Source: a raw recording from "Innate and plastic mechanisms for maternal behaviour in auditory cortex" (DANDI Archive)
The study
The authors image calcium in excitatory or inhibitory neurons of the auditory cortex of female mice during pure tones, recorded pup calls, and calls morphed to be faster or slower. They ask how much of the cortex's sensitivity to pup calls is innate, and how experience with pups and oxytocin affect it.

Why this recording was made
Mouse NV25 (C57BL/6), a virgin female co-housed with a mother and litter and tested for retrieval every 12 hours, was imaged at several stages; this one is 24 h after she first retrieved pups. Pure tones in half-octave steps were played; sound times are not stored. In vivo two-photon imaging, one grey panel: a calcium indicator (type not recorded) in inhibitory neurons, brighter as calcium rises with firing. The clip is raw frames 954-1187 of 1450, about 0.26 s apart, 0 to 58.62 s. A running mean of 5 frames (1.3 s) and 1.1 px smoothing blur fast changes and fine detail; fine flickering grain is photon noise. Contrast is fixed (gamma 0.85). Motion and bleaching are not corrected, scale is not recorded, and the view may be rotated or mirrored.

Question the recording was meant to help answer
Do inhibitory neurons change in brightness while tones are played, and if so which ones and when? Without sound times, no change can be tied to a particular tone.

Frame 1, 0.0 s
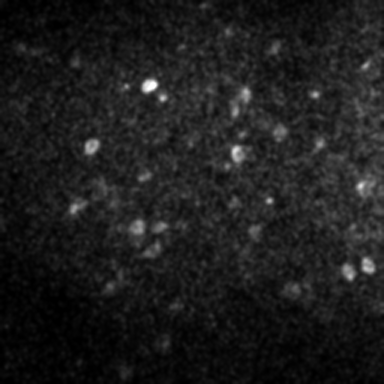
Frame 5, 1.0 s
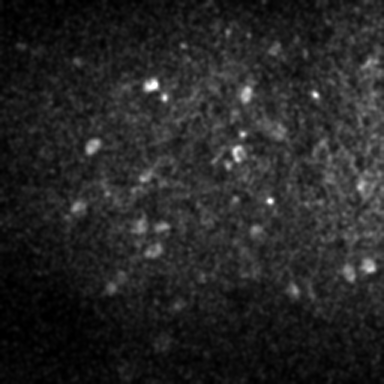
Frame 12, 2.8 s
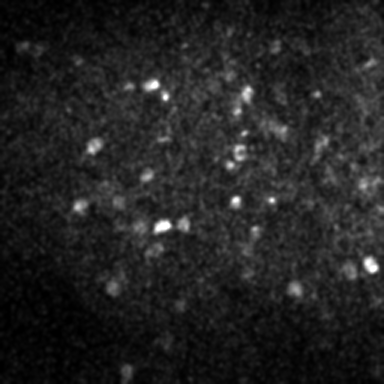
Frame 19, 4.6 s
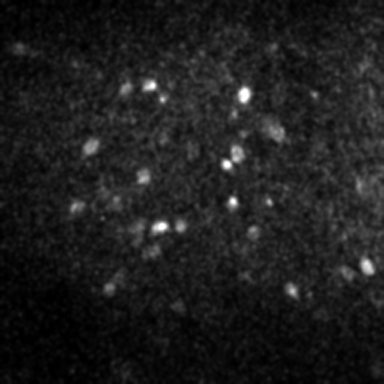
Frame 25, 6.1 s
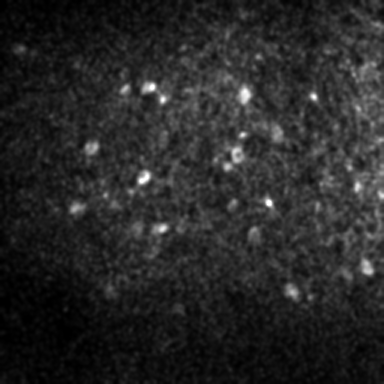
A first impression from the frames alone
Synchronous neurite responses fall on a 5.1 s grid, but only about half of the grid points carry one. Frames: the haze peaks near 1.5, 6.7, 22.0, 42.5, 47.9 and 52.7 s, all close to one 5.1 s grid. It is absent or nearly so near 11.8, 16.6, 27.1, 32.3, 37.4 and 57.9 s, and event sizes differ clearly (6.7 and 52.7 s strongest, 42.5 s weak). Drift has no reason to keep this beat. Inference: tones pace the events, and their identity or the animal's state sets which ones engage the meshwork. The last three responses are consecutive and grow, so a slow state change could contribute as well as tuning.

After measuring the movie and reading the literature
Tissue glow follows a repeating nine-sound order
In four tone recordings from two mice, the glow between inhibitory neurons flashes on a strict 5.12-second beat, and the beats that give a strong or weak flash repeat every nine beats, as expected if nine tones play in a fixed order and some drive the tissue more than others.

What could not be tested comes first. There is no sound log, so no response can be tied to a frequency; the order seems fixed, so tone identity and place in the sequence are confounded; running, pupil and out-of-plane motion are not available.

The observation holds. Between the somata, a fine mesh brightens in brief, field-wide events. Here 6 of 6 clear peaks fall on one phase of a 20-frame (5.12 s) cycle, and 6 of 12 grid windows respond against 3 of 33 at other phases. The rise scales with tissue brightness and its fine texture repeats between large events, though from only three pairs in this movie. One correction: success is graded, with small responses near 16.4 and 32.3 s.

The other movies say what decides success. Put on raw frame numbers, four of four tone recordings from two mice share the same absolute phase: 32 of 35 peaks, against 1 of 12 in two pup-call movies. Response size repeats every nine cycles. Nine is the best of the lengths 2-14 within movies, within mouse and between mice, for haze and for somata, after correction for trying all lengths (p 0.0003-0.0023). Ten within-movie pairs nine cycles apart correlate at 0.92. Averages from the other mouse predict size at r=0.68, 46% of variance over 46 trials. Averaging or cutting the recordings cannot produce a cycle shared by separate files.

The reader suspected that the last three growing responses show a change of state. They are items 2, 3 and 4 of the cycle. These grow in four of four movies, and item 5 then fails in all four. So the growth belongs to the sound order, although state may scale overall gain.

Some results pull the other way. About half the variance is unpredicted across mice. Response maps matched their nine-cycle partner best in only 12 of 20 trials. In the second NV25 field, amplitude correlates with displacement at 0.67 and with pre-tone motion at -0.74, although the signs disagree between movies. A few half-cycle bumps in NV28 are unexplained.

Nine half-octave tones in a fixed order is the simplest account, and 9 x 8 x 20 frames nearly fills the 1450-frame recording; this is inference. Frequency tuning is the likely reason, with sequence effects not excluded. Items 1 and 5 gave no haze response in 10 of 10 trials, perhaps because those frequencies lie outside these sites' range.

Tone-tuned neuropil is known, as are bulk sound responses of inhibitory cells. The source paper could not be opened. The biology is ordinary; what is gained is a recovered stimulus schedule.

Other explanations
1) Slow state change deciding success and the final growth. Against: the consecutive trials at positions 2, 3, 4 grow in 4 of 4 movies (main 0.16, 0.24, 0.54; NV25 second field 0.52, 0.58, 0.94; NV28 0.57, 0.66, 0.68 and 0.34, 0.47, 0.59), and position 5 then fails in 4 of 4. Trend r=-0.21 in main, 0.05-0.07 elsewhere. State may still scale gain. As sole cause 2%.
2) Movement or focus. Amplitude-displacement r = 0.35, 0.67, -0.43, -0.06; pre-tone motion r = 0.41, -0.74, 0.20, 0.00. The 0.67 and -0.74 in the second NV25 field go against dismissing it there. Only in-plane shift is visible, so tone-locked twitches out of plane are untested. 3% as sole cause.
3) Light or electrical pickup at sound onset. Against: rise scales with tissue brightness, 10 of 10 trials at positions 1 and 5 give <=0.10. 1%.
4) Adaptation or other sequence effects instead of frequency tuning. Previous-trial amplitude does not predict the next (r -0.10 to 0.14), but a fixed order confounds the two. About 15%.
5) Scattered or out-of-focus somatic light instead of neurites. Repeatable fine texture argues for resolved processes, but somata carry the same cycle, so the share of each in the haze is unmeasured.

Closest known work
Nearest opened: PMC7269667 (passages). Cortical neuropil carries frequency preference strong enough to alter a cell's best frequency unless subtracted. Same: tone-tuned, field-wide neuropil. Differs: not restricted to inhibitory cells; no maternal context. Left as new: only that inhibitory-cell neuropil in these co-housed virgins shows it, and that the sound schedule can be recovered from the frames.
PMC5614559 (opened, passages): thalamic axon boutons in auditory cortex are frequency tuned; random tone order.
PMC5876454 (opened, passages): field-wide sound-evoked fluorescence of PV and SOM interneurons; 12 kHz at several levels in the passages read.
PMC5767681 (opened, passages): two-photon imaging of PV and SOM somata, half-octave AM tones, neuropil subtracted; fear learning.
PMC8387235 (opened, passages): related maternal study, tetrode and photometry in auditory cortex.
PMC11538960, PMC12685297, PMC4460767: seen in search results only, not opened.

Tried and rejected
- Matching fields between movies by cross-correlation with rotation and mirroring: no match (0.11-0.14), so cells could not be compared across movies.
- Half-cycle bumps (raw mod 20 near 12) in NV28: 3 of 35 peaks are off phase, two of them there; the windows at that phase exceed 0.15 in 4 of 45 trials. Not explained.
- My first statement that positions 2-4 do not grow in every movie was wrong; they do in 4 of 4.
- R2=0.64 used same-mouse movies; the stricter leave-one-mouse-out value is 0.46.
- Uncorrected p values of a check are replaced by values corrected over tested cycle lengths. For 12-14 there are no within-movie pairs.
- Processing as a cause: the running mean is 5 frames in main and 3 elsewhere, centred; it broadens events but cannot create a 20-frame phase or nine-trial cycle shared by separate recordings, and extra 3-frame smoothing leaves the peaks at phase 1-3, with one at 12. It also hides latency. The excerpt holds only 12 trials, so each position is seen once or twice here. Single-plane imaging cannot rule out axial motion.

